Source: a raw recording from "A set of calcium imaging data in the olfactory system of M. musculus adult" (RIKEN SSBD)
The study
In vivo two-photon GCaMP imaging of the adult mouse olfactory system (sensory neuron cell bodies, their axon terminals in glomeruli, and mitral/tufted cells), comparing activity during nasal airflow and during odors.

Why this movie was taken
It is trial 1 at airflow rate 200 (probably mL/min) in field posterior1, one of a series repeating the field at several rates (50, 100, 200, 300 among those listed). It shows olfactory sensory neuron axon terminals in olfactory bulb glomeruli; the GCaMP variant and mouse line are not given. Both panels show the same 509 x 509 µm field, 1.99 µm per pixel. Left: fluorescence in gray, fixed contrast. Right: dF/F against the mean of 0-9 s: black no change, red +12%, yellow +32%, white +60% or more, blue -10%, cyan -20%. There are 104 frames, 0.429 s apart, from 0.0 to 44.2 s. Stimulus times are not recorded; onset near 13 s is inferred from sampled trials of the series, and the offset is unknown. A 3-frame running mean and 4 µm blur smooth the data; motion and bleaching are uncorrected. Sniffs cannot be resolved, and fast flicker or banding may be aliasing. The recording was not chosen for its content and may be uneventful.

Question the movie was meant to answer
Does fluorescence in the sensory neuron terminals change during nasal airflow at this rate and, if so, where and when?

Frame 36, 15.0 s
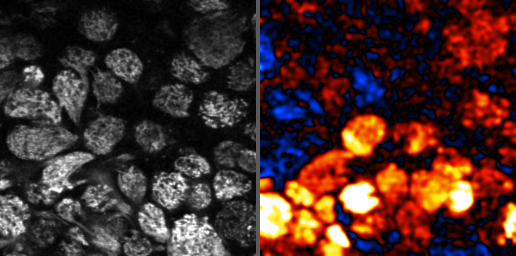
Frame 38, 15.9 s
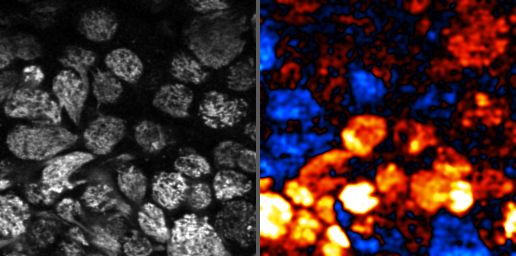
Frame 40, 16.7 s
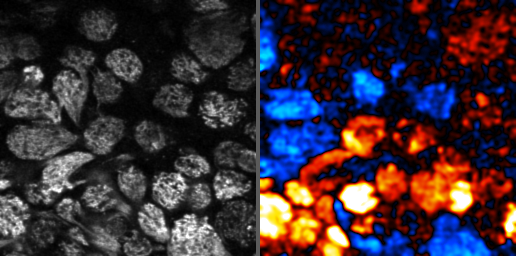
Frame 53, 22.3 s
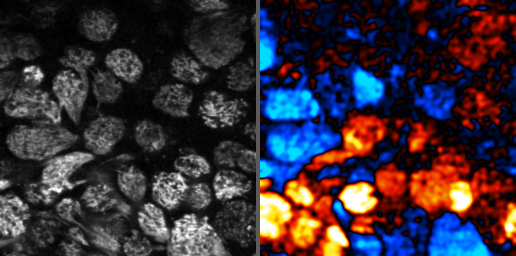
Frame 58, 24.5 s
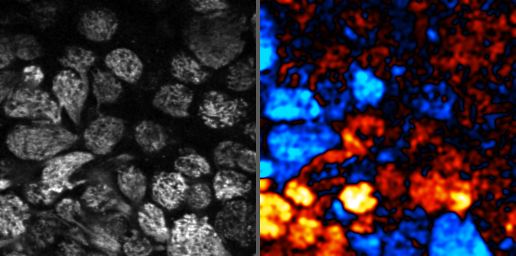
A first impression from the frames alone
Whole glomeruli fall below rest during airflow, lag the excited ones and recover slowly. Seen: several glomeruli fill their outlines with negative dF/F from about 15 s, deepen to roughly 13-20% below baseline by 22 s while the excited glomeruli are already past peak, and recover unequally over many seconds after the excited signal collapses. The summary reports the pattern in two repeats. Known: GABA-B inhibition of these terminals acts mostly within a driven glomerulus, but these show no clear prior rise. Inference: airflow lowers tonic or breathing-driven firing in some receptor populations, or an unusual inter-glomerular inhibition acts on the terminals. Airflow would then send a two-signed message to the bulb.

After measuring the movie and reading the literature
Nasal airflow dims some smell-input glomeruli
While air flows through one mouse's nose, about six of the roughly forty smell-input clusters in view become dimmer instead of brighter, in all six recordings examined at four flow rates, but whether the smell neurons fire less or are held down by active neighbours is not known.

What cannot be tested comes first. There is no record of firing, no cell-body view, reference dye, GABA-B block or zero-flow trial, and one field only. So the cause of the dips is open.

What is seen is firm. During nasal airflow about six of roughly forty glomeruli (8 of 44 segments) dim. Segments were chosen on three trials at rate 200. After subtraction of the median of quiet segments, 46 of 48 segment-by-movie values lie below -5%; in the three movies not used for choosing, 22 of 24 do, at rates 50, 100 and 300. Pre-stimulus excursions span -6.2 to +7.8%. In the main movie the named glomeruli fall by 18 to 36% while two quiet ones fall by about 3%. These percentages are inflated by the panel's black level, so the reader's 13-20% is not contradicted. The mid-right glomerulus dips in one trial only and is not counted.

An optical cause is unlikely. Drift is at most 0.16 pixel in this movie, fine texture is retained and scaled, and in trial 3 a dip ends within 10 um at a border. Axial movement is not strictly excluded. Running averages blur the onset but cannot make glomerulus-shaped falls.

The lag is partly ordinary. Dips cross threshold at 14.6-15.4 s against 13.3 s for excitation, but fitted as a switch-off they start at 13.9-14.5 s with time constants near those of excited glomeruli after flow seems to end. Other movies give slower dips, up to 6.5 s, so this match is not general.

Two readings remain. Reduced resting activity in some receptor types is favoured by rate 50, where visible excitation has gone by 18 s while dips average -12.9% at 18-23 s. Inhibition between glomeruli is favoured by scaling: dips deepen from -12.9 to -21.6% as sustained excitation rises across six movies (rho -0.94). Flow drives both, so this does not decide. Three of eight dipping segments touch an excited one, but so do many that do not dip; distance is uninformative. In 50_3 the field drifts and the dips do not clearly recover, which weakens the key case. I put reduced firing at 45% and inhibition at 30%. Trace or ambient odor could also be the trigger.

The nearest paper I opened, PMC7335155, notes inhibitory odor responses in these terminals. PMC6597857 shows suppression by clean air in output neurons. What is left as new is a repeatable terminal dip during airflow. The probable source, Iwata 2017, could not be opened and may plot it in Figure 1D.

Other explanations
1. Inter-glomerular presynaptic inhibition, about 30% (raised after the checks). For: dips lag by about 1.3 s at threshold, deepen with excitation (rho -0.94), and 3 of 8 dipping segments touch an excited one. Against: about -13% remains at rate 50 when visible excitation has gone. Proximity neither supports nor excludes it: edge gaps of dipping and other segments do not differ (p 0.48-0.91 at four thresholds; 12 of 28 others lie within 20 um of an excited segment without this dip). Slow GABA-B action or excited glomeruli outside the field could rescue it. A paper states that GABA-B reduction is largely intraglomerular.
2. Washout of ambient odor or a trace inhibitory odorant in the air line: a form of the leading reading in which flow itself is not the trigger; inseparable here.
3. Focus or brain movement, about 5%: against, texture, borders, small drift; axial shift not excluded by a reference channel.
4. Blood absorption or vessel shadow, about 5%: against, glomerulus-shaped with a 10 um edge.
5. pH, metabolic or neuromodulatory change at terminals, about 15%: not testable here.
6. Bleaching: rejected where signal recovers (five movies); in 50_3 drift contributes.

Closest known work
Nearest opened: PMC7335155 (passages; Nat Commun 2020): GCaMP3 imaging of sensory terminals and cell bodies; inhibitory responses more easily detected in glomeruli than in cell bodies. Same: negative terminal calcium responses. Differs: odors. Left as new: negative responses during airflow given as the stimulus, repeatable by glomerulus over four rates, in one field.
PMC13116878 (passages opened): resting glomerular activity is uneven and partly airflow-dependent (nostril plug lowers it); argues that it permits graded decreases. Differs: bulb ratios, and airflow there supports activity.
PMC6597857 (passages opened): clean-air inhalation suppresses 21 of 231 superficial tufted and 2 of 89 mitral cells. Differs: output neurons.
PMC7873094 (passages opened): spontaneous firing depends on receptor identity.
Inagaki, Iwata, Iwamoto and Imai 2020, Cell Reports, 'Widespread inhibition, antagonism, and synergy...' (no PMC id found, not opened; reference lists): by title, inhibition of these neurons in vivo, same group.
PMC3027679 (listed, a check, not opened): nasal flow rate reshapes bulbar odor response in rat.
PMC7443284 (tried, not in collection).

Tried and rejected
Could processing produce it? The 3-frame running mean (about 1.3 s) blurs onsets and makes exact lag uncertain, but acts on excited and dipping glomeruli alike. Baseline division cannot make sign-specific, glomerulus-shaped, repeatable falls; black-level subtraction inflates size only. Blur of 4 um cannot create whole-glomerulus dips. A single optical plane means axial movement is not fully excluded. Raw data were not available, only the smoothed 8-bit movie.
Withdrawn from my first draft: that dipping glomeruli are not close to excited ones (3 of 8 touch one), that dip depth hardly scales with excitation (rho -0.94), and that dips at rate 50 end at about 22 s (about -8% remains at 28-32 s).
Rejected: drift; noise; mid-right glomerulus as a dipper. Recovery exponentials were unstable in 100_3, 200_3 and 50_3, and excited offset fits fail in 50_3.

